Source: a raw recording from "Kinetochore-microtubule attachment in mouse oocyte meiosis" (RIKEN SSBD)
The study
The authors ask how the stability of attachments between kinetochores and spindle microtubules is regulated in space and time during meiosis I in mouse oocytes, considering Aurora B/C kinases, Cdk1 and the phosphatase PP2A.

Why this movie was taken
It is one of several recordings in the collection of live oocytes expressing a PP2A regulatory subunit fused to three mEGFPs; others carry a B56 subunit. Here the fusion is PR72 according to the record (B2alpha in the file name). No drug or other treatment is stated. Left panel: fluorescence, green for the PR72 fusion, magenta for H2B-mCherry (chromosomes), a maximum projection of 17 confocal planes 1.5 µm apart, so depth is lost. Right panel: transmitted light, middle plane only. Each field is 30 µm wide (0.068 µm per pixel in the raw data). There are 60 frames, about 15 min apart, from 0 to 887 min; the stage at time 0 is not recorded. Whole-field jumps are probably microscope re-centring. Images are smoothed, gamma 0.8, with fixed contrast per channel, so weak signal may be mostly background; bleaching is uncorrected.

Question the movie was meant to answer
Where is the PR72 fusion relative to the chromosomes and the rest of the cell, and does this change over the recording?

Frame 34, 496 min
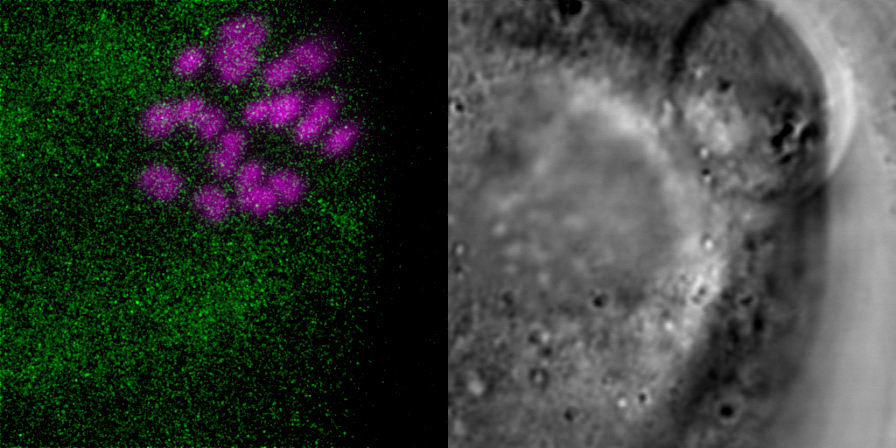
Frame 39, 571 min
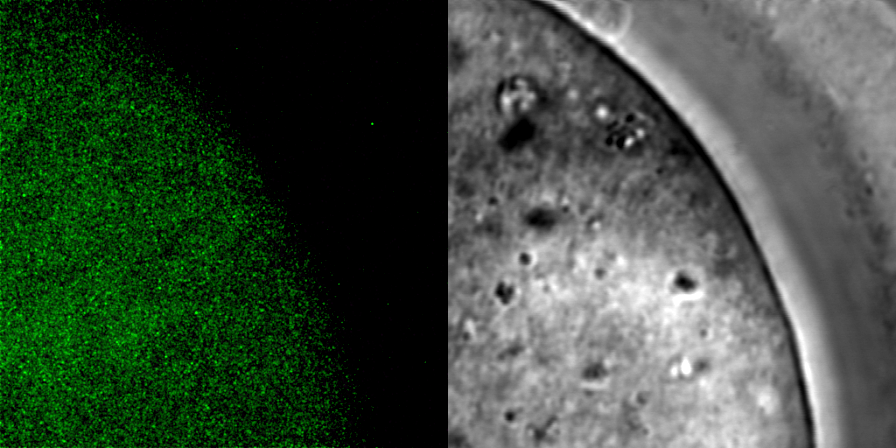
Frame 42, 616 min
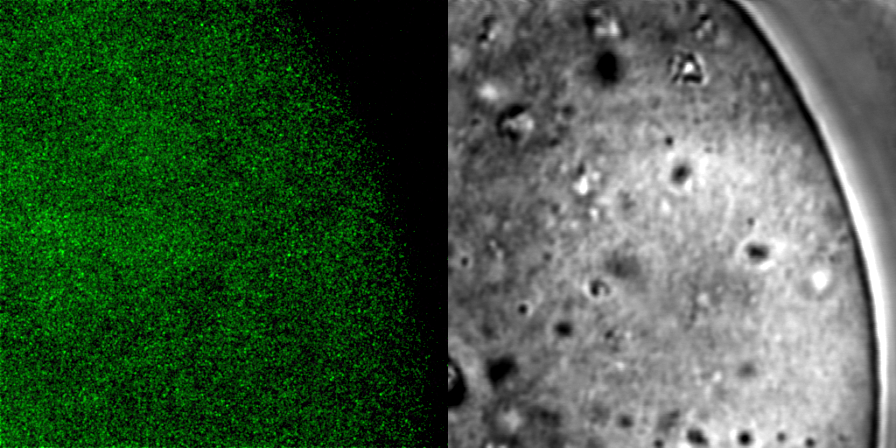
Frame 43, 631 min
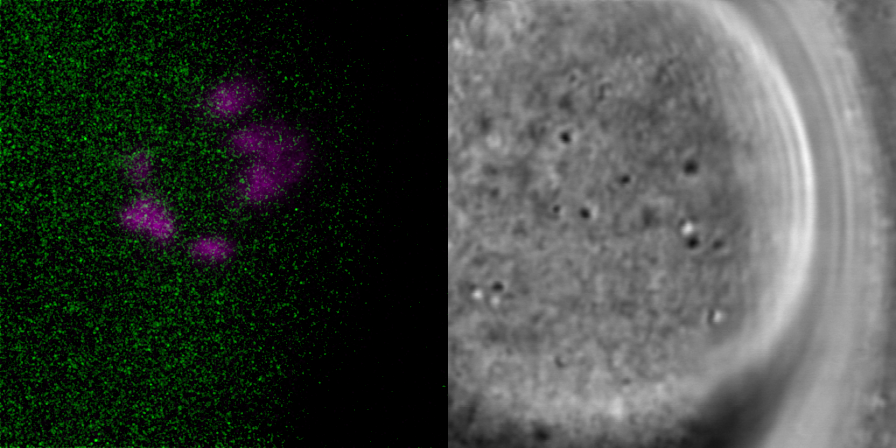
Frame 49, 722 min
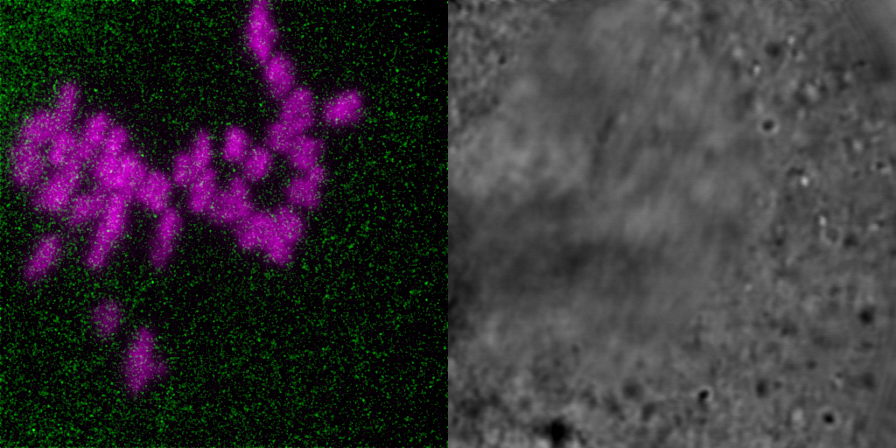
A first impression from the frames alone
Both products of anaphase I apparently return to one spindle, giving a metaphase II-like plate with about twice the normal chromosome number. Frames: 20 bodies are countable at 466 min. Smaller bodies with about 60% of the H2B signal appear at 496 min and a compact mass at 511 min. About 20 scattered bodies are seen at 646-692 min, then about 40 bodies with nearly doubled H2B signal at 722 min, which enter one plate by 827 min. Knowledge: a normal egg keeps 20 dyads after polar body extrusion. Inference: homologues separated but cytokinesis failed or reversed, and the cell entered a meiosis II-like state with both sets. The background mentions no such outcome. It may be an injection, light or overexpression artefact, or an effect of PR72 on furrow completion. Furrow regression itself was not seen.

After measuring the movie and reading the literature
Failed polar body: both chromosome sets share one plate
In one mouse egg cell (1 of 4 that divided in the movies viewed) the chromosomes separated, but about 3.5 hours later both sets came together and lined up in one plate, most simply because the cell failed to finish pinching off a very large polar body.

Not seen, and so untested: the furrow closing or regressing, any membrane marker, depth, tubulin, kinetochores, and the chromosomes between 526 and 616 min. The following concerns one oocyte, 1 of 4 that divided in the movies viewed.

A mouse oocyte normally keeps 20 dyads after meiosis I and discards 20 in a small polar body. This one had 20 countable bivalents at 466 min and separated its chromosomes, then gathered about twice the normal number into one metaphase II-like plate.

A detector tuned to return 20 at metaphase I also returned 20 at 496 min and 18-22 at 646-707 min, then 31 at 722-767 min. It found 31 and 34 where 40 are expected in two other oocytes, and 12-21 in normal MII frames, so 31 means about 40. Chromosome area agrees at 722-752 min (177-189 um2 against 84-125 um2 in single-set MII), although a scattered single set reached 143 um2. The second set is seen arriving: at the left border at 707 min, beside the first at 722 min, mixed by 737-767 min, in one plate at 827 min. This argues against sister chromatids simply falling apart.

Against: at 827-887 min the count, area and H2B total look like one set, which overlap in a maximum projection would cause but which leaves the final plate's content unproved. H2B in a control set also nearly doubles during MII, so the first reader's brightness argument is weak.

At 646-692 min the tracked set lies in a rounded lobe 27-29 um wide with a partial inner edge. At 707 min the inner edge is not seen, though the outer curvature is unchanged; at 722 min no boundary lies between the clusters. I infer an oversized polar body that re-opened (about 50%) or a furrow that never closed (about 37%).

None of five other movies shows the event: three divided and kept separate sets, two had not divided. Both B56 oocytes also made very large polar bodies, so oversize is not peculiar to PR72. The cause is untested, and 1 of 2 dividing PR72 oocytes cannot implicate PR72.

The record and abstract do not mention this; the paper could not be opened. The nearest opened paper, PMC11095938, reports large polar bodies even in control mouse oocytes and failed cytokinesis; PMC10569601 reports furrow regression in worms. What remains is one live case in which both sets enter one plate. Diploid eggs after cytokinesis failure are known from memory, so this is a new case of a known kind.

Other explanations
1. Two groups in separate cells overlapping in projection: about 6%. For: depth is lost, one transmitted plane. Against: clusters mix from 737 min and share one plate for about an hour, with no boundary in the displayed frames f49-60; in L7 the boundary between oocyte and large polar body is visible in this view.
2. Twenty dyads fell into about 40 single chromatids: about 5%. For: the number would double, final H2B total is near the metaphase I level, and H2B rises in a control too. Against: material enters from outside the field at f48 as a second cluster, and area rises from 110 to 177 um2 in one frame. Kinetochores were not imaged.
3. Tracker moved to another oocyte: about 2%. For: jumps and a chromosome-free interval. Against: f48 already shows the tracked set with the second at the border.
4. Sub-variant inside the main reading, furrow never closed and the lobe is only an oocyte bulge: about 37%. For: cytokinesis was not seen, the inner edge is partial. Against: tight curvature and inner edge next to granular cytoplasm at f45-47.
5. Refocusing or H2B reloading: explains part of the brightness, not the count or second cluster.

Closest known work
Nearest opened: PMC11095938 (FMNL2, mouse oocytes; passages). Same: large polar bodies (over 1/3 of oocyte diameter), about 11-19% in its two control groups and 37% after knockdown, and live imaging of failed cytokinesis or central division. Left as new: following both chromosome sets into one MII-like plate, in one oocyte; not described in the passages read.
PMC10569601 (C. elegans; opened, passages): in mutants a furrow 'ultimately regresses with failed polar body extrusion'. Differs: organism, mutants.
PMC5430445 (XY mouse oocytes; opened, passages): both chromatid sets stay in the oocyte at meiosis II. Differs: meiosis II, pronuclei.
PMC5432312 (PP2A-B55alpha knockdown; opened, passages): abnormal asymmetric division. Differs: other subunit, loss of function.
PMC3878103 (MKlp2 inhibitor; opened, passages): polar body extrusion failure, arrest at MI or telophase I; no merging in the passages.
PMC10979585 (KIFC3; opened, no match for the search words). PMC7705106 (Rac/Arp2/3, echinoderms; opened, passages): polar body formation suppressed.
PMC8962687 (LRRK2, large polar bodies): abstract only, a check.
Memory only, not checked: diploid MII eggs of Fmn2-null and actin-inhibited mouse oocytes, probably closer than any of these.

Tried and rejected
Small-scale LoG peaks (sigma 6) split single bodies (35 for 20 known), so the scale was enlarged and checked on other movies. H2B total as proof of doubling: rejected, because a control set nearly doubles in MII and the main movie's total falls back to the metaphase I level by 827-887 min. Counts in the final plate are uninformative because bodies overlap. Automated edge fits failed at f35 and f39 and were uneven at f46-47. Seven searches for polar-body failure or re-fusion gave no report of merging into one plate; one on PP2A subunits gave no PR72 oocyte report; an eleventh search was refused.
PROCESSING: the maximum projection could hide a membrane and lowers counts and totals in crowded plates; gamma was undone and no frame was near saturation after f6. Averaging was not used. The 105-min tracking gap and field jumps, not splicing, are the main excerpting problem. Projection alone does not explain the mixing and shared plate.

